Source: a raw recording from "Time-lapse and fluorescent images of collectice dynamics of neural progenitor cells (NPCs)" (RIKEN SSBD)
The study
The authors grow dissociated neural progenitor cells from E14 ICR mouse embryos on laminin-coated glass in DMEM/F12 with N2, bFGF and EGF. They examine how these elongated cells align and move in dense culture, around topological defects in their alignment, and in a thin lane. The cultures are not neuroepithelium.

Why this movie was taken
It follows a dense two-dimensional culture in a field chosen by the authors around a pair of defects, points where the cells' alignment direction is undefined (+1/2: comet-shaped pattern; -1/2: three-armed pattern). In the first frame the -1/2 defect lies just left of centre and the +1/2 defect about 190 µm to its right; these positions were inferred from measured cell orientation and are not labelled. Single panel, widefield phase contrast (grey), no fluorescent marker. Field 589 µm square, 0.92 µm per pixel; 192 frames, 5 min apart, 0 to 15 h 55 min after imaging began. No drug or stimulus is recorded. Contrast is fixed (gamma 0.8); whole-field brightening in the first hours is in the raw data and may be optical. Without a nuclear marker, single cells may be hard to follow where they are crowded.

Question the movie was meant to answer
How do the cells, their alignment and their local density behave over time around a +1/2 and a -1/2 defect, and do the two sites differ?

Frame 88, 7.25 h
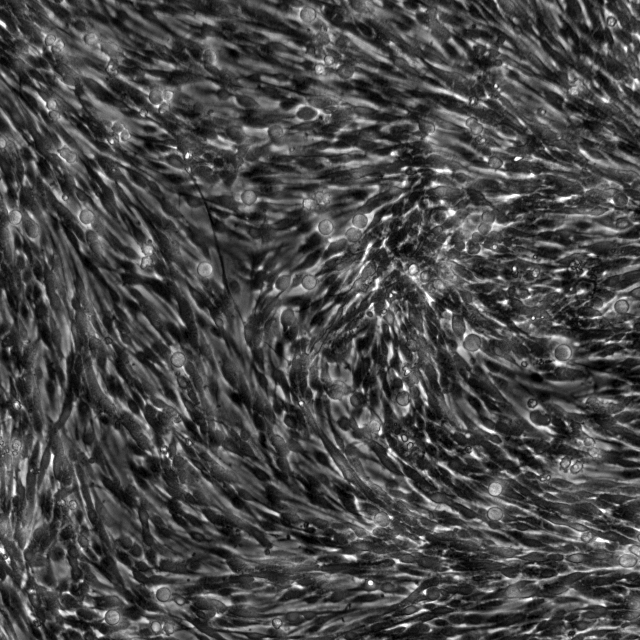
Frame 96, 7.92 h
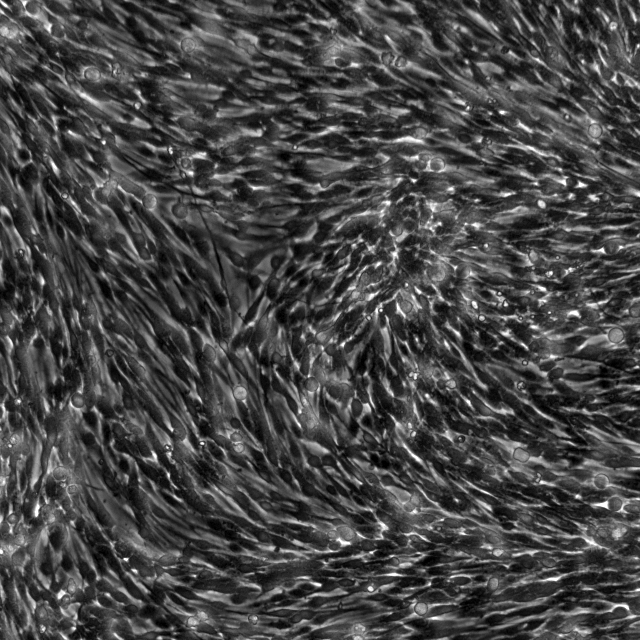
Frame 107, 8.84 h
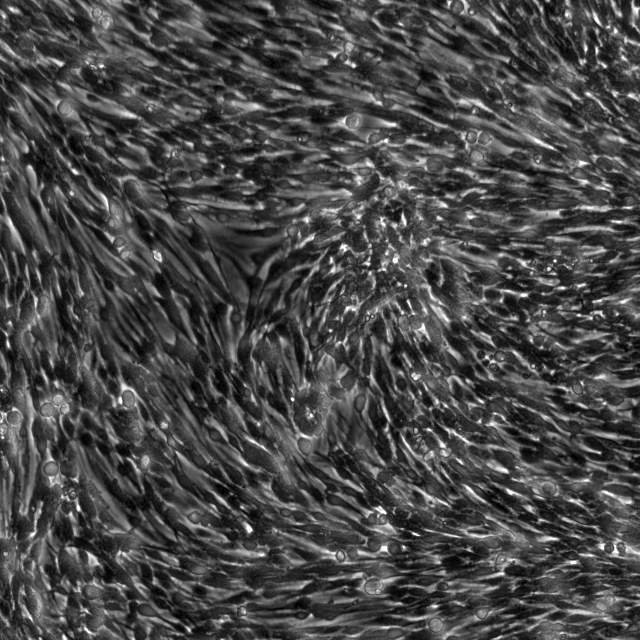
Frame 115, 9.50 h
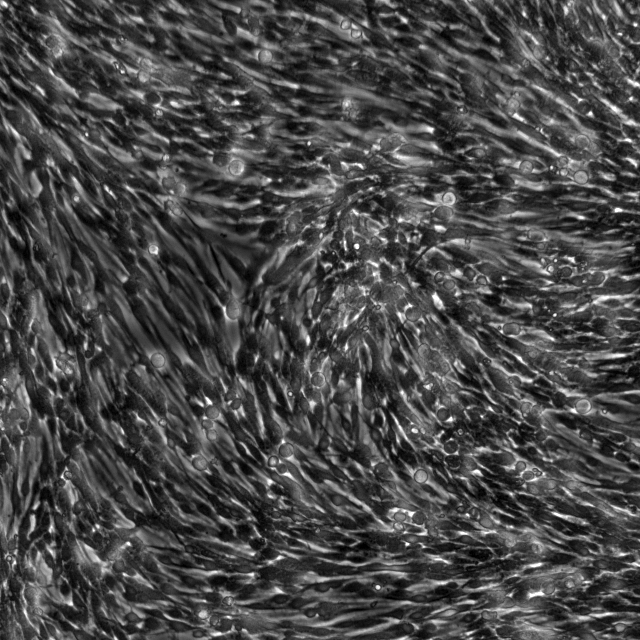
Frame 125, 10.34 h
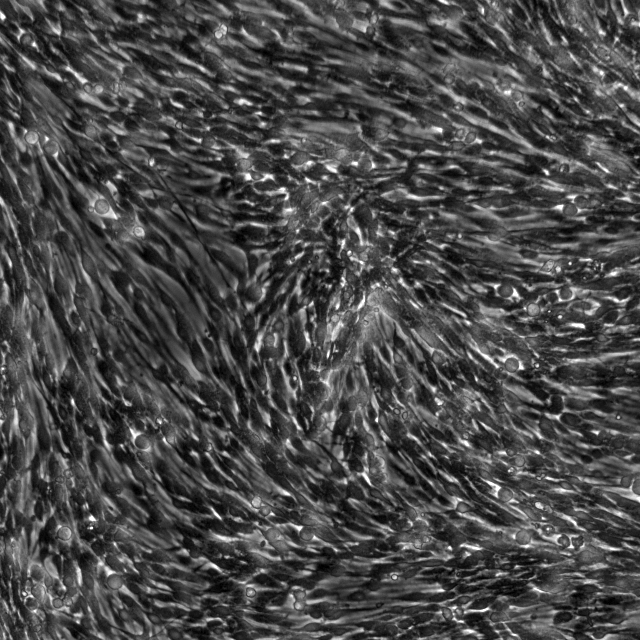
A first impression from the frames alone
The visible cusp of converging cells stays behind while the measured +1/2 defect travels to the -1/2 site. Frames: the point where spindles converge shifts only a few tens of micrometres by eye between about 7.25 and 12.0 h. It is still sharp at 10.3-10.4 h and again at 11.75-12.0 h, on the former tail side. Notes: the averaged-alignment defect moves about 80-90 µm over part of this time and cancels. Inference: the topological core may detach from the splayed, crowded cell structure that marked it, so the defect moves by turning of the cells on its head side and the old core is left as a neutral scar. Density measured around the computed defect and around the visible cusp would then differ, which bears directly on the accumulation question.

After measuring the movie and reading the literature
Fan of cells lags behind one moving defect
In one cancellation event in a dense sheet of mouse neural progenitor cells, the computed centre of a comet-shaped alignment fault moved about 115 micrometres while a fan of converging cells shifted about 30, although disorder at the centre may account for part of that gap.

What cannot be shown comes first. There is one cancelling pair, no second movie that can test it, no nuclear marker for density, and a control in which disorder at the core alone produces a gap of tens of micrometres. The splay test proposed by the first reader comes out against the finding at coarse smoothing, although that test is nearly forced to do so, because splay is largest at any core.

A +1/2 defect is a comet-shaped fault in cell alignment. Here it cancels with a nearby -1/2 defect. Between about 6.5 and 10.5 h the computed core moves about 116 um toward an almost stationary partner, while a template fitted to the fan of converging tail cells moves about 28 um. In non-overlapping 15 min blocks, the two are more than 43 um apart in 0 of 8 blocks before the core leaves, then in 5 of 8 and 6 of 8. Drift is too small to matter.

Could averaging have made this? In part. From about 8 to 11.5 h the core is a disordered patch that breaks into extra pairs at light smoothing, and around f109-112 the core is again beside the fan. Simulated disorder covers the gap seen at f97-106. It rarely covers the gap at f115-127 (1 of 24 draws), and it does not explain why the fan stays at one site in most blocks. Loops of 40 um around that site carried +1/2 charge before (9 of 9 tests) and none in the hours from f115 (24 of 24), but smaller loops on shorter averages still found charge there at times. I therefore hold that a lag is likely and that its size is uncertain.

On the head side, local order drops to 0.08 and the mean axis changes by about 76 degrees between hourly averages, while tail cells stay ordered. Orientations there pass through a nearly flat distribution. Head-side texture drifts toward the partner at 13-18 um/h and fan texture at 3-5 um/h. I infer that the patch extends headward by both loss of alignment and movement of cells; turning alone is not supported. What causes this is untested.

The 'neutral scar' is a temporary remnant: the old site is among the least ordered in the field until about 15 h, then becomes ordinary.

The nearest paper opened describes +1/2 defects cancelling and one-sided flow at stationary defects in myoblasts. What is left as new is the lag of fan behind core, in one event. The presumed source paper was not opened, so its absence there is unproven.

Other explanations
1. Measurement effect of an extended core: smoothing and a disordered patch displace both point core and fan template, making a gap without a lag. For: the patch null reaches tens of um and covers the f97-106 values; extra pairs at 11 um; jump back at f109-112; smoothing spread up to 26 um. Against: only 1 of 24 null draws reaches the f115-127 gap, the fan stays within a few pixels of one site in most blocks f91-112, and 40 um loops there lose their charge. About 30% as the whole account; it contributes in any case.
2. Cells overlap in layers and the orientation read in the patch is that of the upper layer. For: bright fan site (78th-100th percentile), overlapping outlines. Against: no focus stack or nuclear marker; the core zone is often bright too (34th-96th). About 10%.
3. A detached neutral scar that persists. For: low order at the site to about f180. Against: splay and order then become ordinary. About 5%.

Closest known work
Nearest opened: PMC10019763 (passages), spindle-shaped myoblasts. Same: mobile +1/2 defects annihilate with -1/2 at about 20 um/h (here about 116 um in 4 h, 29 um/h); at its stationary defects flow is one-sided with a nearly static tail, and cells accumulate. Differs: contractile cells moving tail-first; the passages read do not compare the core with the splayed tail. It cites neural progenitors as flowing from tail to core and forming mounds. Left as new: a lag of the tail fan behind the computed core, in one event.
PMC12247727 (passages opened): glioma cultures, pairs annihilate and +1/2 motion is mostly tail-to-head. Same direction; no core-versus-fan comparison in the passages read.
PMC5413957 (not opened; abstract): order amplitude and director vary around extended cores in passive liquid crystals; same idea of an extended core.
PMC8791053 (not opened; abstract): theory of flow and self-propulsion of +1/2 defects with friction.

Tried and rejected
Maximum of unit-director splay: locks to the core by construction. Winding loops at 20 um smoothing: blind even before the core left. Brightness and fine texture as crowding proxies: fan and core zones both rank high often, not density. Rotation of cells by flow: predicted rotation too small, but unreliable in the patch. Optical flow was validated only on a rigid shift. Lane movie: shows no alignment. Separation after f127 not used: the fan template becomes ambiguous.

